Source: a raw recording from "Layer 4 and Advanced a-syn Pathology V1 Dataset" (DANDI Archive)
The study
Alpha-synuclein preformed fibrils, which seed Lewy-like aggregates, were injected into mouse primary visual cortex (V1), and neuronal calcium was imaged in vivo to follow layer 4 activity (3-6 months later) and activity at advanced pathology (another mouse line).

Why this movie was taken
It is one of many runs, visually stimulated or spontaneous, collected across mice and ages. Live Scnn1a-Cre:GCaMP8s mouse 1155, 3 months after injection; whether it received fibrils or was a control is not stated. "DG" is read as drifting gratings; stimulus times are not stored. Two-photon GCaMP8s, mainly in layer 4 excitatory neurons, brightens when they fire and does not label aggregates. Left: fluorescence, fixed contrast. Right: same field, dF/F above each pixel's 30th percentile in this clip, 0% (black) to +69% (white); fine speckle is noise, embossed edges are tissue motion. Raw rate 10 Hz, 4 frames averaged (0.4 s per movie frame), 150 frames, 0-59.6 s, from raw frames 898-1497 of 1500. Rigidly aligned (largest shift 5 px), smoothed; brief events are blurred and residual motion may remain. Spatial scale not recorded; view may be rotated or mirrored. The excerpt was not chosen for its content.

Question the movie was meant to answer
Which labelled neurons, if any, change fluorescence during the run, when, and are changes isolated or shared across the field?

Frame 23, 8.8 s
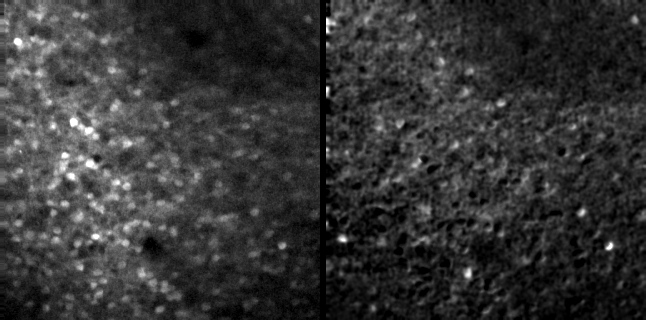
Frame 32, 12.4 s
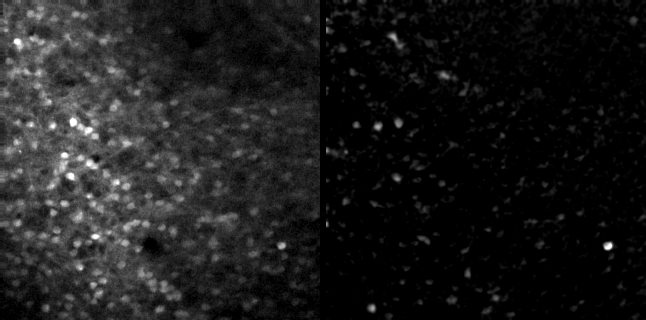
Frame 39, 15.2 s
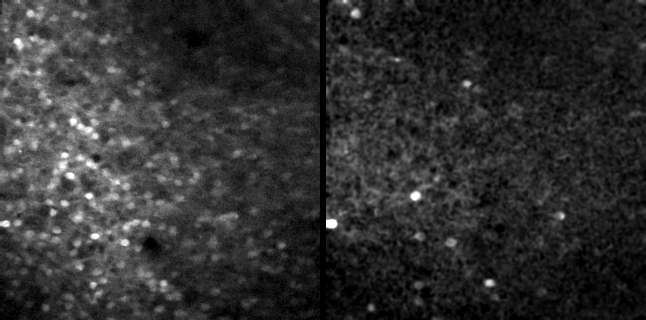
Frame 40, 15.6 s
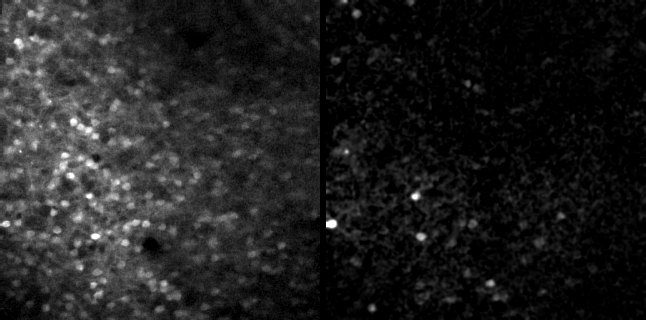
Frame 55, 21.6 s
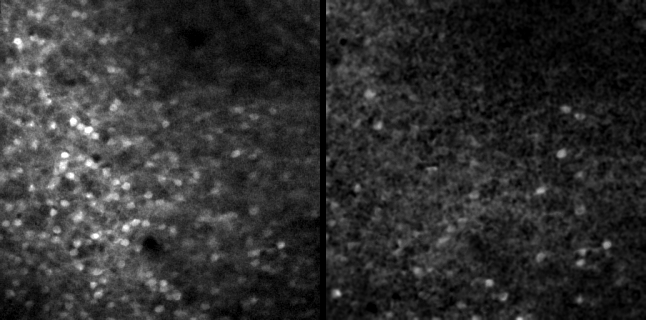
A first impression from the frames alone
The same scattered set of somata reappears in all three stretches of displaced imaging depth. Frames: these widely separated somata stand out near 9-13 s, again near 40-43 s, and largely again at 59.6 s, though the middle cell is weak at 59.6 s. In each stretch the pattern of quiet cells also takes its displaced form. The simplest explanation is optical: returning to the same plane exposes the same cells. Two members, the middle cell and the outer cell of the pair, are also bright at 22-22.4 s without that displacement. Inference: a behavioural state such as running or a posture change could both shift the brain and drive a particular layer 4 set. In other mouse V1 work locomotion raises activity in subsets of cells. The tidy split between depth artefact and real activity may therefore be misleading, because both could share one cause.

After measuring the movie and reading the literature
Brain shifts expose cells that sometimes fire separately
Three times in one minute the imaged brain shifted and the same scattered neurons looked brighter, mostly because the microscope was seeing a slightly different depth, although two of the five named neurons also brightened when the tissue had not moved.

Layer 4 neurons in mouse visual cortex were filmed for a minute, most probably during drifting gratings. The first reader saw the same scattered somata brighten in three stretches and asked whether this is a depth artefact, activity, or both from one cause. The decisive tests, a z-stack and a wheel or pupil record, are not available, so the cause stays inferred.

The observation holds. Alignment padding shows shifts of up to 5, 4 and 3 pixels in stretches starting near 9, 38 and 58 s. After local re-registration the field's pattern returns in each (correlations 0.76, 0.47, 0.51), and all five named cells are raised in all three, some only modestly.

Most of the shared return is optical. Dimming cells are more repeatable than brightening ones: 23 of 33 against 13 of 33 in the extreme deciles of the first two stretches. A score from dimming structures in one stretch predicts the other, and quiet pixels at 41.6 s look most like those at 10-12 s. The five are not privileged: of 329 regions 8 passed the three-window test, including only two of the five.

Optics is not everything, but the surplus is smaller than it first looks. Two of five cells, outer and middle, have events while the tissue is nearly in place. This is ordinary: 88 of 329 regions do. A third, below the gap, has only a slow late plateau; low and corner have none. At matched depth, early versus late, three of five (middle, outer, corner) brighten by 0.20-0.28 while the typical region changes by 0.005, and still by 0.18-0.26 with lateral shift matched. Against this, middle has no surplus at 42.4 s on a whole-structure match, outer little at 59.6 s, and the corner's last-frame jump coincides with a depth change. The test recovers few moderate injected transients, so it cannot clear the other two cells.

The tidy split is therefore incomplete. Events staggered between cells argue against one state recruiting one set, but do not exclude it, since low and corner rise only with the shift. Visual drive is a plausible source of the separate events: five of five grating movies show a 4 s pattern rhythm that the spontaneous run lacks; for these cells this is untested.

A recurring displaced pattern appeared in one of three scorable other movies. No source paper was found. In mouse V1 running is known to move the focal plane, raising some structures and lowering others (PMC7318612), and to modulate layer 4 cells (PMC5030095). This is a caution for these data, not a new effect.

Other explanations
1) Optics alone, about 12% for the whole set; cannot be ruled out for below gap and low. For: two-sided change, structural return, matched-structure result for middle at 42.4 s. Against: outer and middle events with little shift; corner excess.
2) One behavioural state drives a fixed layer 4 set and the shift, about 10-13%, not excluded. For: layer 4 cells respond to locomotion in print; low and corner have no undisplaced event (0 of 2); middle rises at 36.8 s (0.30, depth score 0.06), one frame before 1 px lateral shift is detected. Against: cells are staggered (outer flat at 38-39.2 s at depth score 0.5-0.94, then up) and 2 of 5 also fire without shift. Middle, outer and corner fall at 43.6-44.8 s with the same 2 px lateral shift, but depth score fell too (0.60 to 0.38), so that is only weak evidence. Depth-regressed patterns do not recur positively (-0.39, -0.18, -0.26), but the regression would itself remove a state signal.
3) Grating repeats as the source of individual events. For: the field mean has a 3.95-4.03 s component in 5 of 5 grating movies and not in the 1 spontaneous run (strongest peak in 3 of 5); ROI patterns correlate more at multiples of 4 s than at half cycles in 5 of 5 (main, low-depth frames, 0.041 vs -0.036; spontaneous -0.002 vs 0.002). Untested for the named cells: no stimulus times. Does not explain shifts or dimming.
4) Bleaching or saturation: saturated pixels 0.1%; field level rises and falls with no one-way decline. Unlikely.

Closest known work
Nearest, opened (passages only): PMC7318612, Ryan et al. 2020. Same: awake mouse V1, 60 s with drifting gratings; two running bouts lowered one ROI and raised another as the focal plane moved, and correction changed the apparent correlation with running. Differs: VIP synaptic boutons, measured running and a reference volume; here layer 4 somata and no behaviour record. Left as new: only that it is seen in this dataset, with 2 of 5 cells also active without shift.
PMC5030095, Pakan et al. 2016 (opened, passages only): layer 4 excitatory cells respond to locomotion much as layer 2/3. Differs: running measured; passages read do not treat a co-occurring depth shift.
PMC5289925 (not opened; abstract): most neurons keep a stable degree of locomotion modulation over 14 days.
PMC8643497 (not opened; abstract): cortical circuit dysfunction after striatal alpha-synuclein seeding; not about motion.

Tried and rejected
Depth regression then residual correlation between stretches: negative, but forced by fitting on the same stretches. Cross-half linear depth prediction of single cells: R2 -0.39 to 0.41, so poor, lowered also by calcium events and scaling. Matched-depth test: injected transients recovered 4%, 6%, 14% and 58% at 0.1, 0.2, 0.3 and 0.5, so its nulls do not count. Comparing 59.6 s with all frames of depth 0.6-0.8: 55 of 329 ROIs changed by over 0.15, so stretch 3 is not matched by this one number. A 30-32 s stimulus block as the cause of stretch spacing: depth autocorrelation peaks near 30 s (0.76), but with three episodes and no log nothing is concluded. Shift p for movies with no usable pair is meaningless and ignored.
Processing: 4-frame averaging blurs onsets; rigid alignment pads edges (the bright dots at the left edge) but cannot remove depth change; the 30th-percentile baseline and clipping act on the right panel only and hide dimming there, so I used the left panel, inverted for gamma. None makes the pattern return in my re-registered data, but the 60 s excerpt truncates stretch 3.

